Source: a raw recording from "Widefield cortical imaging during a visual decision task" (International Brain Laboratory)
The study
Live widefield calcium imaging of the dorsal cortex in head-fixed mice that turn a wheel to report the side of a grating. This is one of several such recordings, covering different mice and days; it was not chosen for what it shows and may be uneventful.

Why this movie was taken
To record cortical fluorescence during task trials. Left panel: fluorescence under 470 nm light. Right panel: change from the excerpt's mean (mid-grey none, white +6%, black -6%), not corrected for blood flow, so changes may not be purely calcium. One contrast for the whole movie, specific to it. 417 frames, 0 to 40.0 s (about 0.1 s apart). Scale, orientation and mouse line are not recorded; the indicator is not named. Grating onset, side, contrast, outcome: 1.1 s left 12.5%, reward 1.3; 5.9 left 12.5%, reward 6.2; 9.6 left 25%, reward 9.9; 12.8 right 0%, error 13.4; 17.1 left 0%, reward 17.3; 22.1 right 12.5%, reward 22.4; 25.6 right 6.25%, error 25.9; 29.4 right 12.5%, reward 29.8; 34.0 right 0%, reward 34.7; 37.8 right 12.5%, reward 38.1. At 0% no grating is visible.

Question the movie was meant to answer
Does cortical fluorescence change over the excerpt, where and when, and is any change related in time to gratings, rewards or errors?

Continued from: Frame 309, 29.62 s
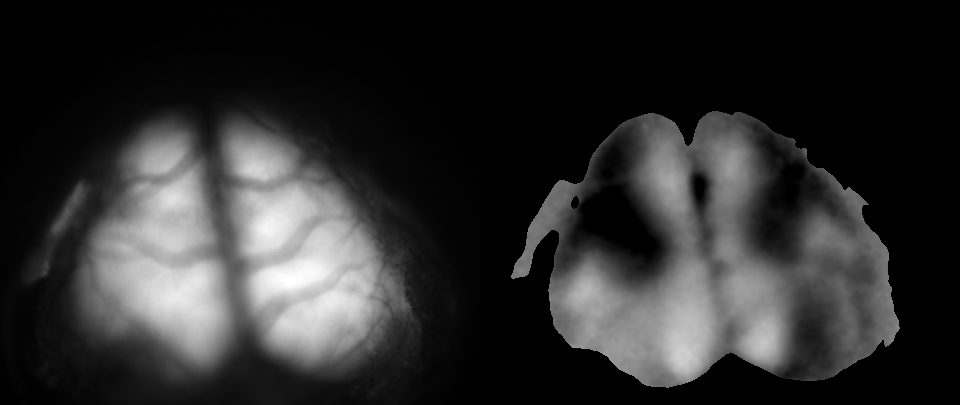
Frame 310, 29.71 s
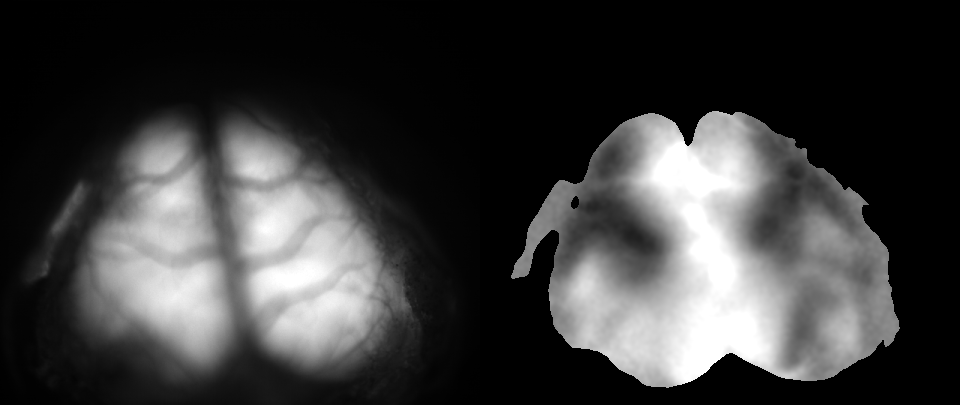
The sinus region flips from the darkest part of the midline to beyond +6% within about 0.1 s, probably because blood is displaced as the mouse turns the wheel. Frontally it swings by more than 12%, and brightening also runs out along the frontal veins that join it, while the veins themselves do not shift sideways. Calcium can rise this fast, but the sinus contains no neurons, and light scattered from adjacent cortex would not explain why much of it outshines that cortex.

A comparable step has come 0.2 to 0.3 s after the onset of every one of the seven earlier trials, whatever the grating's side or contrast. Here it precedes the 29.8 s reward by about 0.1 s, so reward cannot be its trigger, and it also occurred on two error trials. The turn, bracing or the go tone remains the best candidate, though none is visible.

Most of the cortex brightens in the same step, including medial frontal and posterior medial areas. The frontolateral dips become shallower but persist. In other mice activity spreads across dorsal cortex just before the wheel moves (PMC8324299), so motor recruitment probably continues the frontal rise seen at 29.62 s, but it cannot be separated from the disturbance, and no one-sided visual response emerges.

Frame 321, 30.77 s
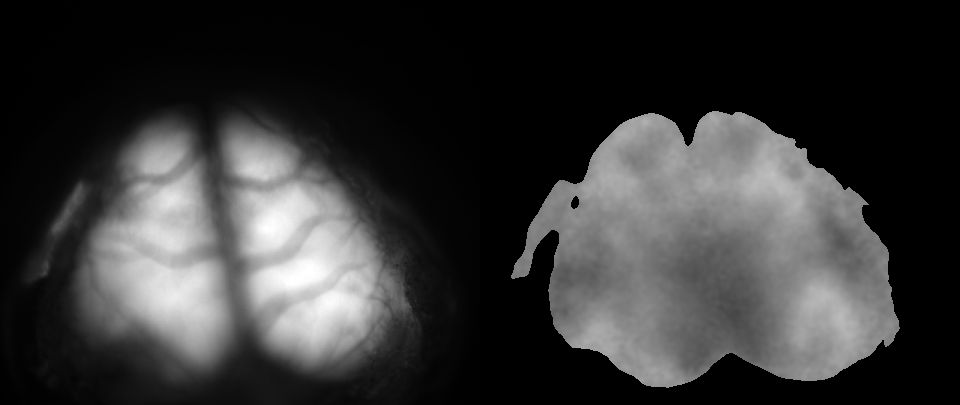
The cortex shifts from its pre-grating state to a frontolateral one around reward, then quietens within about a second. By 29.90 s, 0.1 s after reward, the frontolateral dips have mostly filled and medial frontal cortex is bright on both sides. By 30.19 s a focal frontolateral patch reaches about +4% in the hemisphere that had the deeper dip. A similar patch followed earlier rewards in the same hemisphere, so sensorimotor neurons engaged by licking or the finishing wheel turn probably drive it, though neither is visible. It fades to a weak, paired elevation by 30.58 s.

The sinus fades into the bright medial cortex around it by 29.90 s, then stands out again from 30.10 to 30.29 s as a narrow line with spots along it, and is inconspicuous by 30.58 s. Two pulses so close together, with the vessels staying in place, fit repeated small displacements of blood.

At 30.77 s a modest dip spans the posterior midline, where signal was high a second earlier. Inflowing blood or quieter retrosplenial neurons could explain it. One posterolateral patch, probably visual cortex, rises modestly, too late to be the initial grating response.

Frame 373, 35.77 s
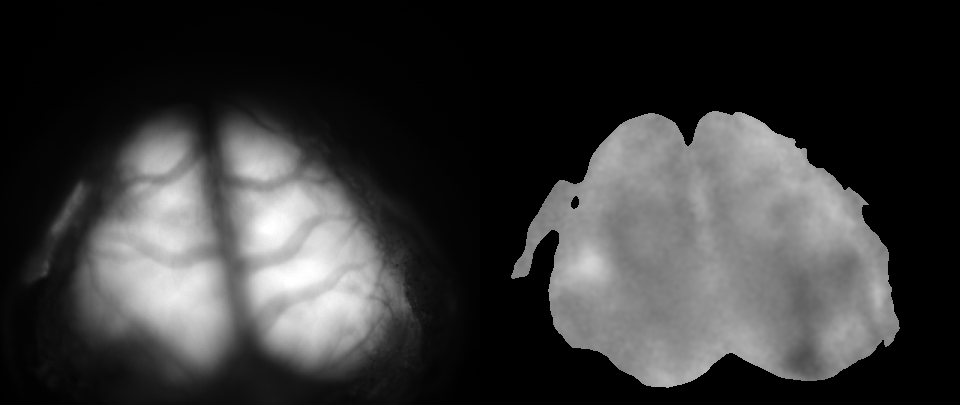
Sensorimotor cortex produces a strong paired burst between trials, so this activity needs no grating, reward or error. Both frontolateral sites, dipped at 31.63 s, climb from about 32.6 s and reach roughly +6% at 33.27 s, matching the burst around the first error, while posterior cortex is low. The sinus was beyond +6% near 31.9 s and at 32.6 s, but falls to -6% by 33.17 s as the burst grows, so the two signals separate. Calcium in neurons engaged by spontaneous forelimb, wheel or mouth movement is the likeliest source. Frontolateral activity is thus not specific to trials, although it has risen on each one.

By 34.13 s, about 0.1 s after trial onset, both patches have become dips. A posterolateral patch in one hemisphere is raised although no grating is visible, so this pattern is not a grating response.

This slower trial pulls apart events that usually coincide. One frontolateral site turns upward about 0.2 s after onset and reaches +2% by 34.52 s, before the 34.7 s reward. Most of the rise at the other site, and the sinus step to beyond +6%, wait until 34.81 to 34.90 s. Early motor preparation, then the turn itself, would fit. Both sites are at 4 to 5% by 35.00 s. Most of the cortex is near average by 35.77 s, apart from a small lateral patch, perhaps somatosensory, and a posterior dip in the other hemisphere.

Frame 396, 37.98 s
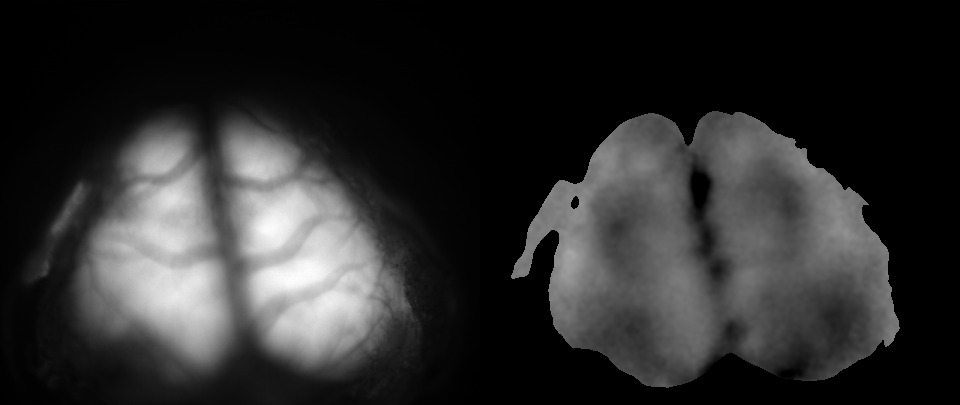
The cortex reaches the last grating in a low state, after another brief posterior disturbance. The sinus brightens at about 36.0 s. Signal beside the posterior midline then slides from nearly +2% to -4% over about 0.5 s, leaving at 36.54 s a smooth dip over the posterior midline and adjacent cortex, close to -6% along the sinus, and it is gone by 36.92 s. It crosses the sinus, so added blood is likely, but its paired outline and gradual course also suit retrosplenial neurons falling quiet. Like the dips at 8.08 and 15.96 s it comes about a second or more before a grating, so these dips are not locked to trial onset.

A focal posterior patch, probably visual cortex, is bright in one hemisphere at 36.92 s without a grating. At 37.02 s the sinus exceeds +6% between trials, so its brightening does not require a turn for reward. Frontolateral cortex rises by 37.3 s, and from 37.4 s the sinus darkens.

At 37.98 s, about 0.2 s after the grating and 0.1 s before reward, frontolateral and posterolateral cortex is low on both sides and the frontal sinus is beyond -6%. No visual or turn-related brightening is apparent yet. The posterolateral dips, already developing before the grating, show that raised posterior cortex is not a constant pre-grating feature.

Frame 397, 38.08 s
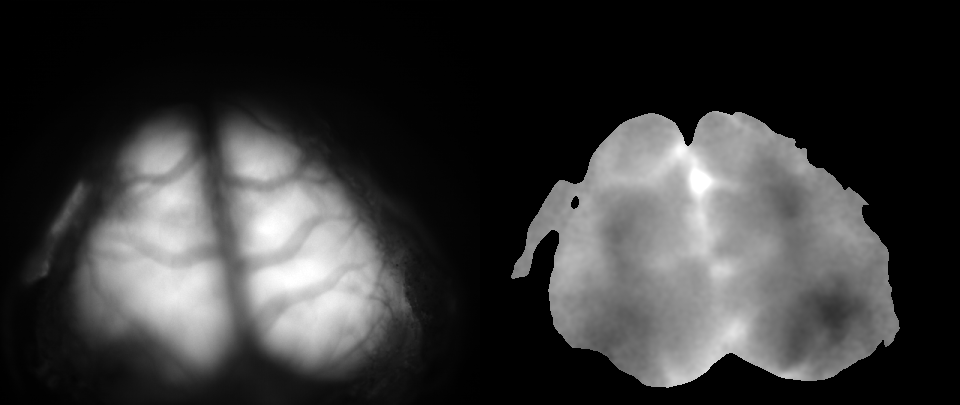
Blood is probably displaced as the mouse makes its rewarded turn. The frontal sinus swings from beyond -6% to +6% within about 0.1 s, and the brightening spreads along the frontal veins joining it on both sides, to spots further back and to the posterior rim. This vessel-following outline, with the veins keeping their place, again argues against neuronal firing or sideways brain movement as the main source.

A dark-to-bright sinus step has now accompanied all ten trials. In nine it comes 0.2 to 0.3 s after onset, with left, right and invisible gratings and before both errors and rewards; in the slow trial it came about 0.8 s after onset, close to reward. That regularity points to the turn, bracing or the go tone, although none is visible and the sinus also brightens between trials.

Frontolateral cortex rises in the same step, as in the earlier trials, but the dips become only shallower in one hemisphere, so any motor recruitment cannot yet be separated from the disturbance. Most of the cortex reaches near or slightly above average. One hemisphere's posterolateral dip, probably in visual cortex, stays deep, suggesting a more local cause such as neuronal suppression or added blood. Neither hemisphere shows a clear visual response.

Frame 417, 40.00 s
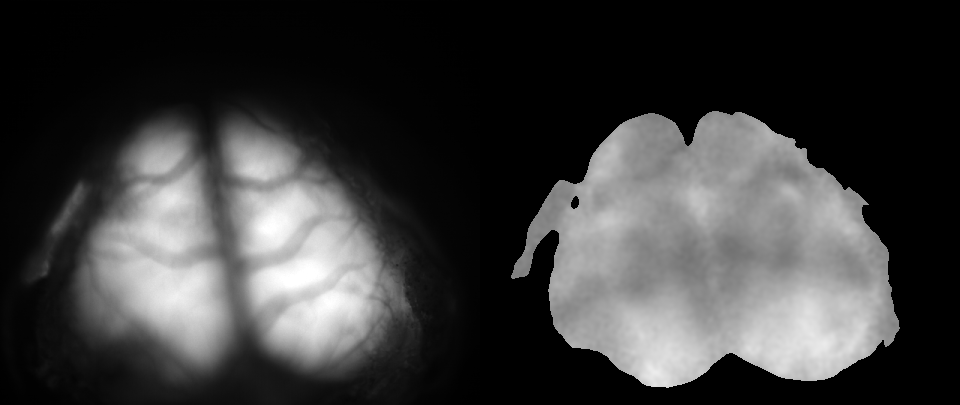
The cortex moves from a focal sensorimotor state to a posterior one after reward. By 38.37 s, 0.3 s after reward, a frontolateral patch is bright in one hemisphere and nears +6% at 38.46 s, so sensorimotor neurons engaged by licking or the finishing turn probably drive it. The patch fades by 39.04 s as central cortex dips on both sides. The opposite posterolateral dip has filled by about 38.5 s. The sinus brightens again to beyond +6% and stays bright frontally until 39.90 s, long after the patch has gone, consistent with displaced blood.

Posterior cortex, probably visual, then rises near or beyond +6% in both hemispheres between 39.5 and 39.9 s, most strongly where the dip had been, and is partly down by 40.00 s. Its spread away from the sinus favours calcium. In the standard task the grating stays for 1 s after reward (PMC8137147), so its offset near 39.1 s could contribute to a rise that steepens at about 39.5 s; similar posterior rises also occurred without a reward before them, leaving arousal or spontaneous activity possible.

Across the excerpt, all ten trials carry a step from low to high frontolateral signal, clear on both sides in nine, usually starting 0.2 to 0.3 s after onset. It is not tied to grating side, contrast or outcome, and similar bursts occur between trials. No clear one-sided grating response emerges.

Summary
The dorsal cortex sums calcium signals from many neurons, seen through blood that absorbs the light. Over 40 s it passed through brief regional states lasting from a few tenths of a second to about a second, against no obvious lasting trend. The clearest regularity is a step on every trial. Frontolateral, probably sensorimotor, cortex was usually low at onset, perhaps because the mouse held the wheel still, and then rose to between +2 and +6% on at least one side. The rise usually began 0.2 to 0.3 s after onset (1.35, 6.15, 9.81, 13.08, 17.31, 22.40, 25.87, 29.71, 38.08 s), before or together with the outcome. The sinus stepped from dark to bright with it. In the slow trial (34.0 s) one frontolateral site rose first and the sinus followed near reward. A paired burst at 33.27 s came between trials. Posterior cortex, probably retrosplenial and visual, often rose between trials or just before gratings; at 27.98 to 28.46 s its activity passed outward to lateral areas. Posterior dips also recurred (0.87, 8.08, 15.96, 28.94, 36.54 s), from added blood, quieter neurons or both. Surface veins never moved sideways measurably, so displaced blood explains the sinus better than lateral brain shift or neuronal firing.

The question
Yes for trials, less clearly for their parts. Fluorescence changes by more than 6% in places: frontolaterally (33.27 s), posteriorly (27.98, 39.81 s) and along the midline (29.71 s). Frontolateral cortex and the sinus rise on all ten trials, with left, right and invisible gratings; shifting the trial times along the recording matches the average rises less than 2% of the time. On the 13.4 s error trial the rise began 0.3 s before the outcome, so outcome cannot start it. Onset, go tone and turn cannot be separated, since wheel and body are unrecorded here. In other mice, widespread activity precedes the wheel turn at about 0.23 s (PMC8324299), which fits. No clear one-sided grating response appears, but full-contrast gratings in two other sessions of this mouse gave no consistent one by the same comparison, so a small response cannot be excluded. The weaker frontolateral side reached about +5% after both errors and after only one of eight rewards, too few to call an error signal.

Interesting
1. The trial-locked sinus and frontolateral step recurs in two other sessions of this mouse and, more weakly, in one of another mouse. Turning, bracing or the tone may change blood in the sinus while motor cortex activates. Confidence is high for the timing, moderate for a vascular sinus signal and low for the trigger. In GFP mice, fluorescence also rises at locomotion onset (PMC12119086). A calcium-independent excitation channel, wheel and body video, and tone-only trials would test this.

2. Posterior medial activity passed to posterolateral and then lateral cortex on both sides, followed by a posterolateral dip (27.98 to 28.65 s). It could be a spontaneous wave through connected areas. Confidence is moderate for the sequence and low for its cause, since it was seen once. Longer blood-corrected recordings with pupil tracking, or silencing the posterior source, would test it.

3. Frontolateral and posterior cortex often moved in opposite directions (6.63 to 7.50, 9.62, 27.98, 29.42 s), perhaps as behaviour alternates between moving and holding still. Confidence is low to moderate, because 37.98 s is an exception. Correlating blood-corrected regional signals with wheel speed and licking across many sessions would test it.

